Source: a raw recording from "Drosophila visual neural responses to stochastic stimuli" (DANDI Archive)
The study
The authors image motion-detection neurons in the optic lobe of living fruit flies during visual stimulation. They alter ion channel expression in single cell types to ask how input timing sets the speed tuning of direction-selective T4 (light edges) and T5 (dark edges) cells.

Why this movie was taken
It is one of many recordings made to compare manipulated flies with controls. By its label this female is a genetic control: cac (calcium channel cacophony) RNAi transgene with no target cell type. T4 and T5 express GCaMP6f, brighter when calcium rises. Left: fluorescence. Right: dF/F against each pixel's 25th percentile, black -78.6%, white +725.1%. The session included random gratings, but what was shown during this clip is not stored. The clip is the first 780 of 12762 raw frames, 4 averaged per frame (about 0.31 s), 0 to 59.69 s; this assumes 13 Hz (a series header says 3 Hz, taken as an error). Stored frames appear already motion-corrected: black margins and jumps can occur and can distort the change panel. Horizontal stripes or uniform flicker are probably stray stimulus light. Scale not recorded; the view may be rotated or mirrored. Nobody chose the clip for its content; it may be uneventful.

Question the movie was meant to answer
Does T4/T5 fluorescence change during the session in this control fly, and if so where and when?

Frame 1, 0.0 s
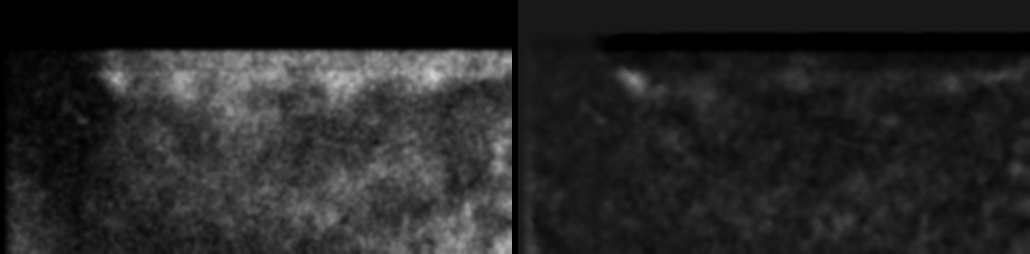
T4 and T5 neurons compute the direction of visual motion in the fly's optic lobe. T4 dendrites in the medulla compare signals from neighbouring columns about light edges, and T5 dendrites in the lobula do the same for dark edges. Inputs that differ in timing make each cell fire best for one direction and a limited range of speeds. Their axons sort by preferred direction into four lobula plate layers. Depolarisation lets calcium in, which GCaMP6f reports. The study alters ion channels in single cell types to shift this tuning. Here the cac RNAi has no driver for its target, so calcium channels should be intact and any response should be a normal reference.

At the start, labelled neurites fill most of the field, densest in a patchy band along the tissue's cropped edge, with dimmer, mottled neuropil beyond. The band is probably a layer of axon terminals or dendrites, though one frame cannot say which, nor separate T4 from T5. Most of the neuropil sits near its own baseline, so the band's brightness mainly reflects dense labelled processes. One compact spot at the band's end stands well above baseline, possibly a local calcium rise, although tissue displacement at that boundary could produce it too.

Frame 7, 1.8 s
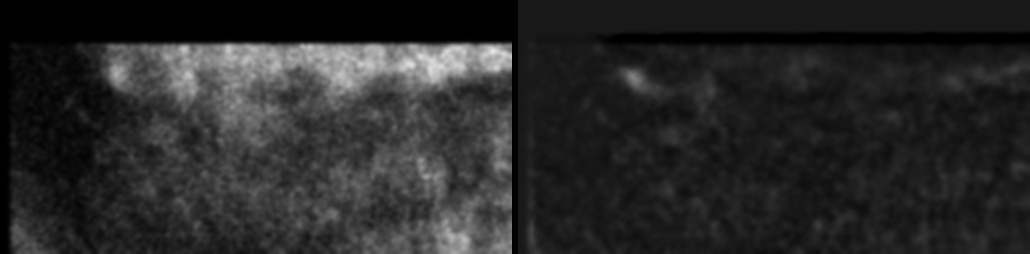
T4 and T5 show no clear new calcium response over these two seconds: away from the tissue's edges the neuropil stays near its own baseline, with only small, scattered flicker. The band looks wider and somewhat brighter, mostly within the first 0.6 s, but the change panel shows no matching rise along it. The brain has probably shifted slightly, bringing more of this densely labelled layer into view.

The spot at the band's end stays above baseline throughout. GCaMP6f signals usually fade within about a second after a brief calcium rise, so a single short response is unlikely. Sustained calcium entry in a few processes could hold it up, but displacement now looks more likely: the spot lies where labelled tissue meets dark background, and the cropped strip reads far below baseline, so labelled tissue must occupy that strip for much of the clip. Quiet T4 and T5 would fit a blank or weakly driving stimulus, though the stimulus is unknown.

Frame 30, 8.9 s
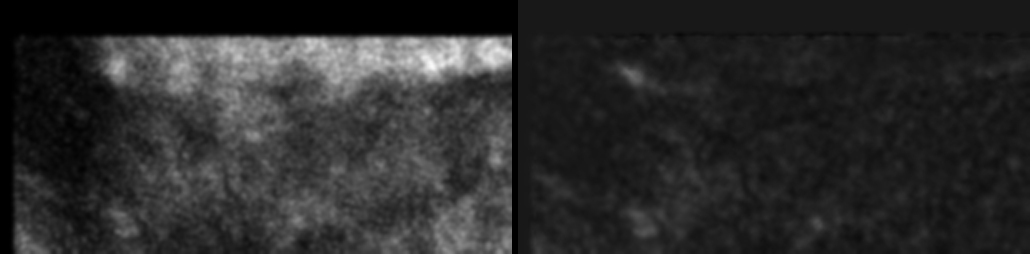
T4 and T5 stay quiet until about 8.3 s, and then small groups of processes probably begin to take in calcium. At 8.6 s a compact patch rises in the neuropil below the band's end, on the far side from the band, and by 8.9 s it stands about 50% above baseline, with fainter strands toward the nearby lower corner and a weak patch further along the lower neuropil. Neighbouring columns view neighbouring points, so separate patches could mean that something has appeared in several small parts of visual space.

Calcium is more likely than tissue movement: the cropped border moves in the same steps, but the labelled tissue itself shifts very little, and the patch remains when that shift is followed. Other flies of this dataset, imaged with the same protocol, also become active at about 8.6 to 9.2 s, which points to a visual stimulus starting rather than spontaneous firing.

The spot at the band's end has now lasted nearly nine seconds, further weakening a brief response there. The formerly empty strip now holds labelled tissue at baseline, which supports the displacement reading.

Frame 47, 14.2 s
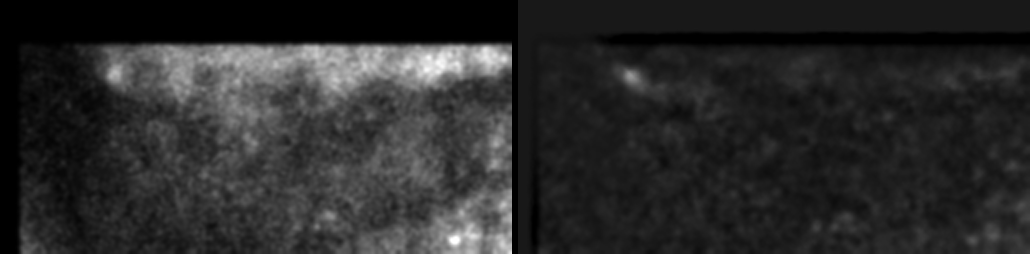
Activity in T4 and T5 now sweeps across the dimmer neuropil, while the band stays near baseline. The patch below the band's end fades by 10.2 s as one further along rises, peaks at 10.2 to 10.5 s and again around 11.7 to 12.3 s, and dims by 13.2 s; so long a signal needs repeated or sustained input. A second, moving response starts at 11.4 s, when a thin, winding neurite lights beneath the band's end. Processes at the nearby lower corner follow at 11.7 to 12.3 s, a patch nearer mid-field at 12.3 to 12.6 s and the next at 12.9 s. The corner diagonally opposite the spot is rising by 13.2 s and stays raised at 14.2 s.

This order persists when tissue shifts are followed, so calcium is favoured over movement. T4/T5 neurons are retinotopically organised (PMC8769539), so an edge crossing the eye would activate columns in turn. Other flies of the dataset show a sweep at the same time, which makes visual drive likely. The unlabelled background brightens from 11.4 s, perhaps stray light from a lit screen; if so, a light edge, T4's stimulus, is the better guess. The spot at the band's end persists.

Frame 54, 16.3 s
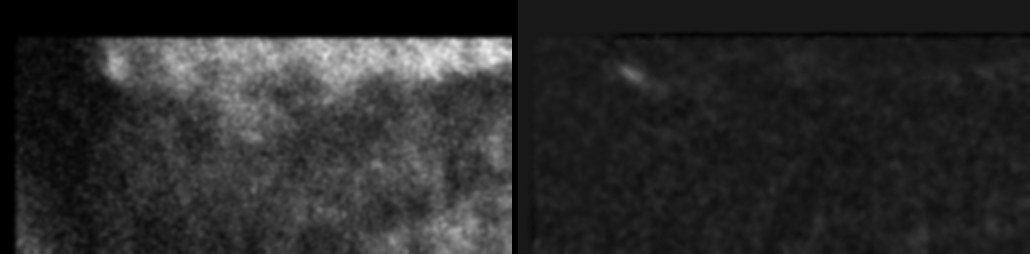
A local group of T4 or T5 processes in the corner diagonally opposite the persistent spot takes in calcium and then clears it, probably as the last station of the sweep that began below the band's end. The rise, under way since about 13.2 s, strengthens at 14.5 s, when compact bright points appear there and a neurite-rich strip beside them also brightens to about twice its baseline. The strip dims first, the points are still bright at 14.8 s, and the signal falls through 15.4 s to near baseline by 16.3 s. A fade over about a second fits GCaMP6f, and the longer rise suggests several processes joining in turn, as they would while an edge passes.

The cropped border was nearly still during the strongest rise. It shifted between 14.8 and 15.4 s, but the fall remains when that movement is followed, so calcium clearance explains it better. The dense band shows no matching response, so this was not a field-wide activation. The spot at the band's end remains, only slightly weaker, still best explained by displacement.

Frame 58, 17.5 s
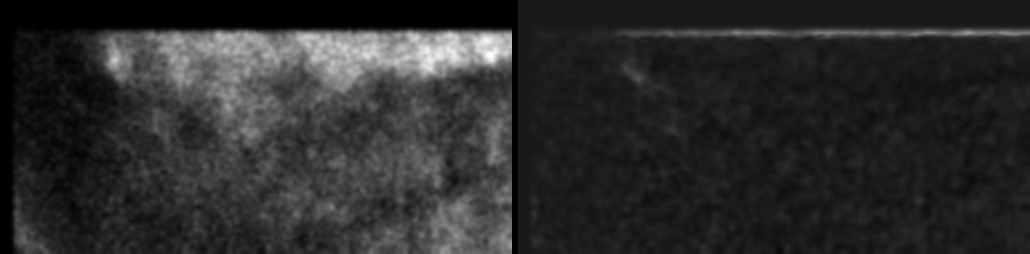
T4 and T5 are mostly quiet again, with both the dense band and the dimmer neuropil near baseline. In the corner that responded around 14.5 s, a small point brightens faintly at 16.6 s and is gone by 16.9 s. That is too weak and brief to call a second response.

The long-lasting spot at the band's end finally weakens, clearly by 16.9 s and further by 17.5 s, while the tissue shifts outward into the strip that was empty at 16.3 s. The labelled processes there stay bright in raw fluorescence. The raised signal lies along their inner flank and fades as they move away from it, as expected if displacement had placed bright neurites over a usually darker spot. This strengthens the displacement reading, though a falling calcium level could contribute. The bright line along the cropped edge likewise marks tissue entering that strip, rather than T4 or T5 activity, since the band beneath it does not rise.

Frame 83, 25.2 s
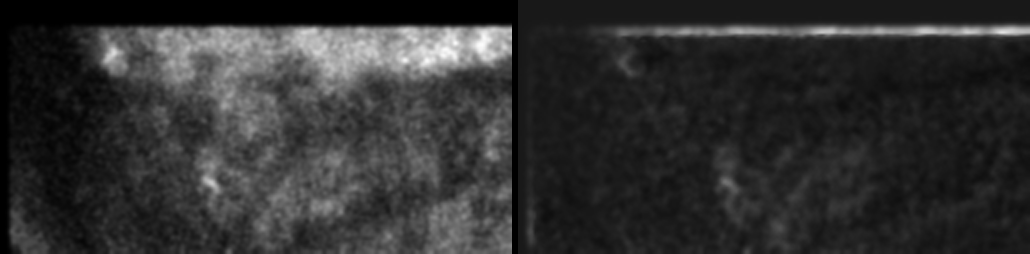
Small groups of T4 or T5 processes take in calcium at separate sites in the dimmer neuropil, first weakly and then in a second ordered sweep, while the dense band stays near baseline. A faint rise far from the band at 18.8 s becomes a broken row of patches by 20.0 s and is gone by 21.5 s. After a quiet spell, a streak of processes lights below the persistent spot at 23.4 s, peaks at 23.7 s and is fading at 24.0 s. A winding string nearer mid-field follows at 24.6 s, doubles its baseline at 24.9 s and is already dimming at 25.2 s, when processes beside it, farther from the spot, brighten.

The order is the same as at 11.4 to 14.5 s, from below the band's end toward the opposite corner, as expected if an edge crosses neighbouring columns in the same direction again. Most other flies of the dataset show a sweep at this time, so visual drive is likelier than spontaneous firing.

These signals remain when tissue shifts are followed. The spot at the band's end strengthens as tissue retracts at 20.0 s and weakens as it moves outward, further supporting displacement.

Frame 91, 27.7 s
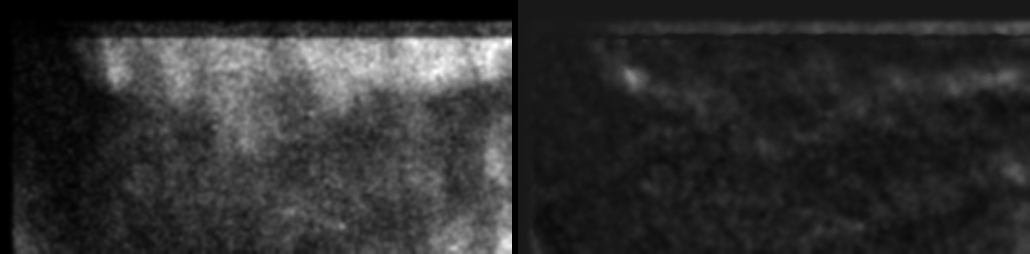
The second sweep of T4 or T5 activity runs on across mid-field and probably into the far corner. By 25.5 s the winding string and its compact point have faded, and patches beside them, toward the lower margin and away from the persistent spot, are brighter; both are back near baseline by about 26.2 s. Labelled processes in the corner diagonally opposite the spot then brighten from 26.5 s and peak at 27.1 s, modestly, at about 40 to 50% above baseline. This rise remains when tissue shifts are followed, so weak calcium entry there is likely, as in the first sweep.

The unlabelled background, raised since 11.4 s, falls back between about 24 and 26 s. If it reports screen light, the screen darkened as the activity crossed, so a dark edge driving T5 cells is the better guess for this sweep.

At 27.7 s the tissue jumps inward. A raised rim appears along the band's inner flank and the persistent spot strengthens in the same step, as expected when bright neurites move over usually dimmer neuropil. The rim is therefore probably displacement, not calcium entry into the band.

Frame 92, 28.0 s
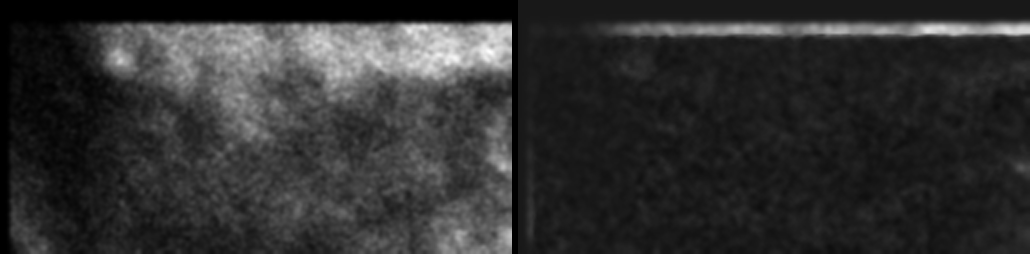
T4 and T5 are nearly quiet at 28.0 s, and the raised rim along the band's inner flank proves to be movement rather than calcium entry. The tissue springs back outward within one 0.3 s step, and the whole rim disappears at once. The persistent spot almost vanishes with it, although its compact cluster of neurites is still bright in raw fluorescence, just carried outward. Had calcium been high in these processes, GCaMP6f would probably have left some fading signal in them, so this is the clearest support yet for displacement at both sites. The strong line along the cropped edge is labelled tissue re-entering the strip, as before.

The faint traces near the lower margin at 27.7 s are also gone, so they too may have come from the jump. Processes along the field's side edge, beyond the band's far end and toward the corner below, behave differently: with the movement followed, their signal about halves in this step instead of vanishing. That is how a fading GCaMP6f response would look, so they are probably clearing the calcium of the sweep's last stage.

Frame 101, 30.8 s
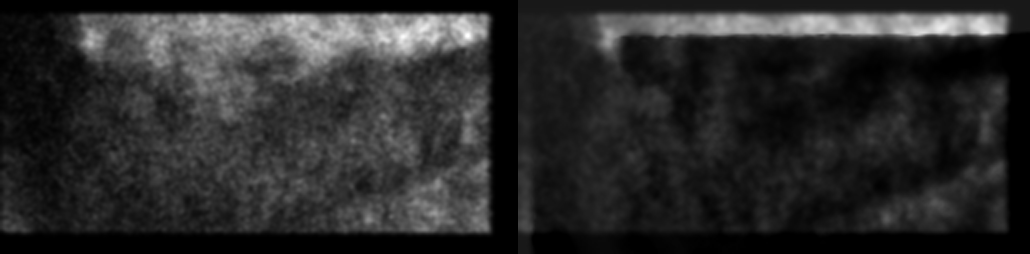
T4 and T5 stay quiet from 28.0 to 30.2 s: the dense band and the dimmer neuropil hold near baseline, with no local patch rising and fading. By 30.2 s the dark gap between the band's far end and the neighbouring neuropil sharpens, and labelled processes in the near corner become more distinct without rising above baseline. A slightly different depth of tissue has probably come into focus.

At 30.8 s the labelled processes jump outward and sideways together. Weakly labelled neuropil now lies where the band's inner part usually sits and reads below baseline, so this is not inhibition lowering calcium. The bright strip, the spot at the band's end and probably the raised corner processes are the same displacement, though weak calcium in that corner cannot be excluded.

The processes move with the crop borders, so earlier notes that blamed brain movement should allow that motion correction itself made much of the shift.

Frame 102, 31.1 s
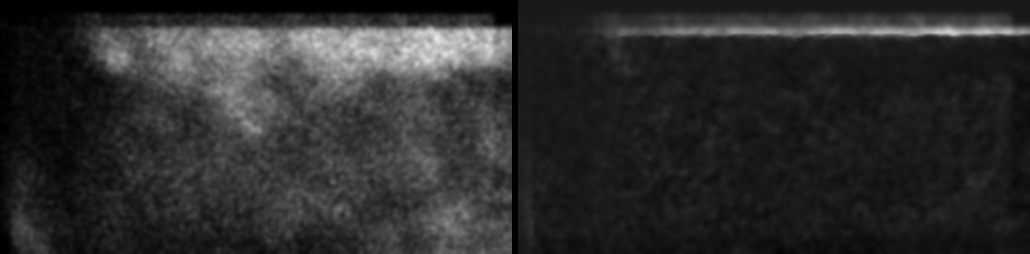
T4 and T5 are quiet at 31.1 s, and their labelled processes are back in their usual places after the jump at 30.8 s. The inner part of the band and the neuropil beneath it, which read below baseline one step earlier, return to baseline together as the crop borders move back. That abrupt, joint recovery fits a reversed displacement and gives no sign of inhibition ending or calcium entering.

The apparent rise in the corner near the band's far end collapses in the same step, leaving only a faint outline. GCaMP6f usually takes longer to fade, so weak calcium there now looks unlikely. The outline, and the dim strip of tissue beyond the edge, are probably left by a still-shifted raw frame within this average. The cluster at the band's end and the processes in the opposite lower corner are bright in raw fluorescence but near baseline, so they are probably densely labelled rather than active.

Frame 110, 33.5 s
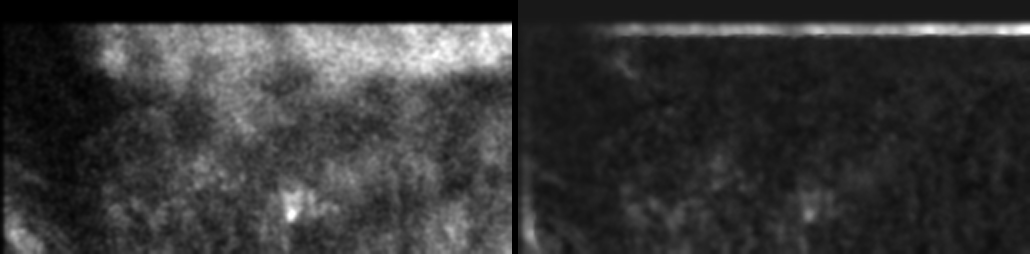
Small groups of T4 or T5 processes take in calcium one after another again, after a quiet spell from 31.1 to 32.3 s, and this time the far corner leads. At 32.6 s processes in the corner diagonally opposite the persistent spot brighten sharply in raw fluorescence, to about 60% above baseline, then largely fade by 33.2 s. A patch near the lower margin, below the band's end, has risen by 32.9 s and holds through 33.5 s, with strands toward the lower corner beside it. At 33.5 s a compact point lights up nearer mid-field, with a looser, mottled string of processes between it and that patch.

These rises remain when tissue shifts are followed, which favours calcium over displacement; the whole field looks crisper at 32.6 s, though, so a change in depth may have contributed in the corner. The dense band shows no matching response, so the activity is local. Other flies of the dataset also become active at about 33 s, so a stimulus seen by all is likelier than spontaneous firing. Two groups far apart rising almost together suggest more than one contrast in view, or subtypes answering the same one differently.

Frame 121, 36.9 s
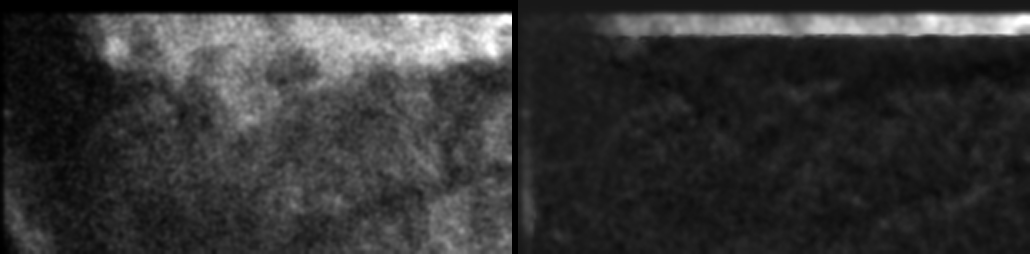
T4 or T5 activity crosses the neuropil in the reverse direction, from mid-field back toward the band's end, with the strongest response so far at its start. The compact point from 33.5 s becomes a bright cluster at 33.8 s, three times its baseline, with a looser patch beside it toward the band's end. The cluster has begun to fade at 34.2 s, has dimmed sharply by 34.8 s and is near baseline by 35.7 s. That fall over about a second fits GCaMP6f.

Activity meanwhile moves on: a patch at the lower margin peaks at 34.5 to 34.8 s, and processes below the band's end, one of them winding, peak at 35.1 to 35.4 s and fade by 36.3 s. The order holds when tissue shifts are followed, and other flies of the dataset sweep in this direction at the same time, so an edge crossing successive columns is the likely cause. The unlabelled background brightens again at about 34.5 s; if that is screen light, a light edge driving T4 cells is the better guess.

By 36.3 s T4 and T5 are quiet. The faint outlines at 36.9 s come with another outward shift and a dark notch in the band, so they are probably displacement or a depth change.

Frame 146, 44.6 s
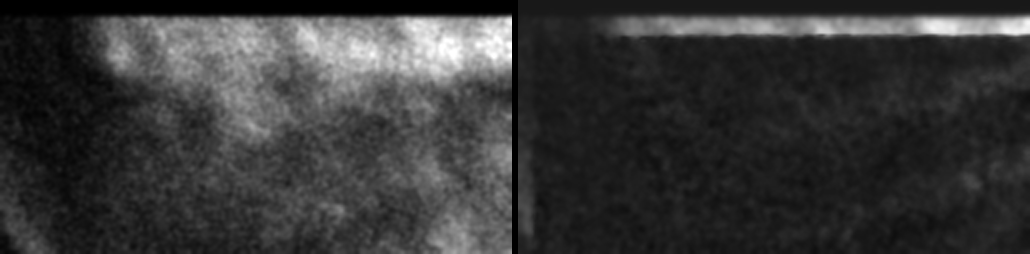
T4 and T5 are mostly quiet for these nearly eight seconds, after the run of local responses that ended near 36 s. The dense band and the neuropil beneath it stay close to baseline, and no patch clearly rises and fades before the last step. The faint outlines from 36.9 s have gone by 38.2 s, in keeping with displacement. A few small points near the lower margin at 40.6 and 43.4 s are too weak to call responses. The unlabelled background stays brighter than before 34 s; if that is light from a steadily lit screen, this quiet fits cells that need moving edges rather than brightness alone.

The labelled tissue stays outward throughout, and the once-persistent spot stays near baseline although its neurites remain bright in raw fluorescence. This further supports displacement there.

At 44.6 s processes in the corner diagonally opposite that spot rise about 20 to 35% above baseline. The tissue shifts inward in the same interval, and a faint rise along the band's inner flank fits that movement. The corner's rise, however, remains when the shift is followed, so a weak calcium response is probably starting there.

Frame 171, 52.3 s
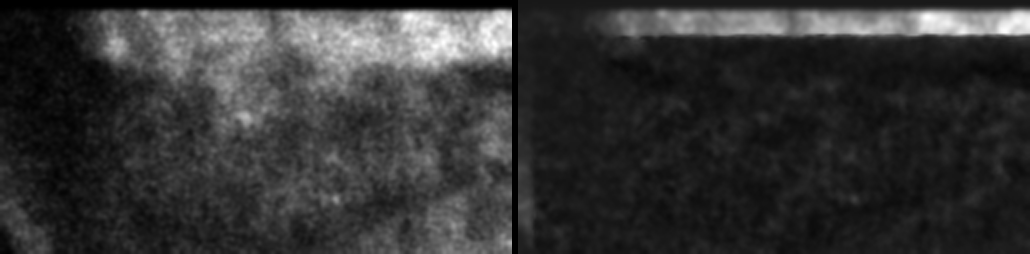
T4 and T5 activity sweeps across the neuropil a fourth time, again from the far side back toward the band's end. The corner opposite the once-persistent spot peaks weakly at 44.9 s and fades by 45.5 s. A winding process lights at mid-field at 46.2 s; activity then spreads toward the band's end, reaching the next processes at 46.5 s, the lower margin at 46.8 to 47.1 s and processes below the band's end at 47.4 to 47.7 s, before fading by 48.6 s. A branched neurite nearer the start also stands out sharply at 47.1 s, so the order is not perfect. It holds when tissue shifts are followed, and other flies of the dataset sweep the same way at the same time, so a moving edge is the likely drive. The unlabelled background falls back by about 48 s; if that is screen light, a dark edge driving T5 cells is the better guess. The dense band does not join in.

A faint, diffuse rise at mid-field lasts from 48.9 to about 50.8 s while the tissue shifts back and forth, so it is probably weak calcium rather than displacement. By 52.3 s T4 and T5 are mostly quiet; the darker gap beside the band fits outward displacement, not inhibition.

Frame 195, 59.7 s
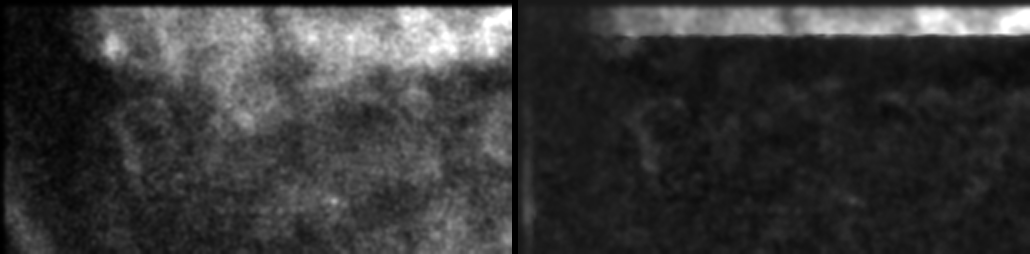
Separate groups of T4 or T5 processes become active again after about five quiet seconds, probably as a stimulus cycle restarts. Near the mid-field lower margin a streak rises at 57.2 s, peaks at 57.5 s, stays about 50% above baseline until 58.8 s and has mostly faded by 59.7 s, so its input probably lasted over a second. A weaker patch rises below the band's end at 57.5 s. A compact cluster at the side edge, below the band's far end, appears at 58.2 s, peaks at 58.5 s and fades by 59.1 s, as a brief GCaMP6f response would. All remain when tissue shifts are followed.

At 59.7 s a winding process appears below the band's end, matching in place and form the one that lit at 11.4 s, at the start of the first sweep. The clip ends before any fade and the field sharpens here, so refocusing is not excluded, but calcium is likelier: the renewed activity began about 48.6 s after the first, as in other flies.

Over the minute, this control fly's T4 and T5 show local responses that sweep twice in one direction and twice in the other, with no convincing one in the dense band. Other flies share this timing, so most of it is probably visually driven.

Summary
T4 and T5 neurons compare signals from neighbouring visual columns to detect the direction of light and dark edges. Depolarisation lets in calcium, which GCaMP6f reports. In this control the cac RNAi has no target cell type, so calcium channels should be intact.

The neurons were quiet for about 8.3 s, then small groups of processes in the dimmer neuropil took in calcium in turn. After the first patches (8.6-10.5 s), activity swept from below the band's end toward the opposite corner at 11.4-15 s and 23.4-27.7 s, then mainly in reverse at 32.6-36 s and 44.6-48.3 s. The strongest response, a mid-field cluster, peaked at 33.8 s and faded by 35.7 s. Weaker patches came near 20 and 50 s, and activity restarted at 57.2 s. The dense band, perhaps axon terminals or dendrites, never responded convincingly. The long-lasting spot at its end, the flank rim at 27.7 s and the apparent dip at 30.8 s followed tissue or registration shifts, so they are probably not calcium.

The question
Yes: T4/T5 fluorescence changes, in small local groups within the dimmer neuropil, each usually rising within tenths of a second and fading over about one to two seconds. The changes and their order remain when tissue movement is followed. The brightest changes in the change panel, along the cropped edge, are displacement. Five other flies of the dataset, recorded with the same protocol, become active at nearly the same clip times (8.6-9.2 s) and show sweeps in the same windows, most of them in the same direction, so most of the activity is probably visually driven, not spontaneous. The stimulus itself is not stored, and the movie cannot separate T4 from T5 with certainty or measure how this control differs from manipulated flies.

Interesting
1. The four sweeps start roughly 11 to 12 s apart, two in one direction and two in the other. T4/T5 neurons are retinotopically organised (PMC8769539), so wide moving edges crossing the eye, perhaps shown before the gratings, would do this. Confidence is high for the order and shared timing, moderate for the stimulus. The stimulus log would test it.

2. The unlabelled background brightens at about 11.4 and 34.5 s and falls back at about 25 and 48 s, during successive sweeps. If this is stray screen light, the first and third sweeps followed light edges and the second and fourth dark edges. T4 prefers light and T5 dark edges (PMC7069908), so the sweeps may alternate between the two types. Confidence is low to moderate, since scattered fluorescence could contribute. Stimulus records or T4- and T5-specific drivers would test it.

3. The dense band stayed near baseline while dimmer neuropil responded. It may be a different compartment or layer, view a part of space or prefer directions that were not stimulated, or have responses diluted by high resting fluorescence. The difference is fairly clear, its cause is not. Volumetric imaging with full-field edges in many directions would separate these.

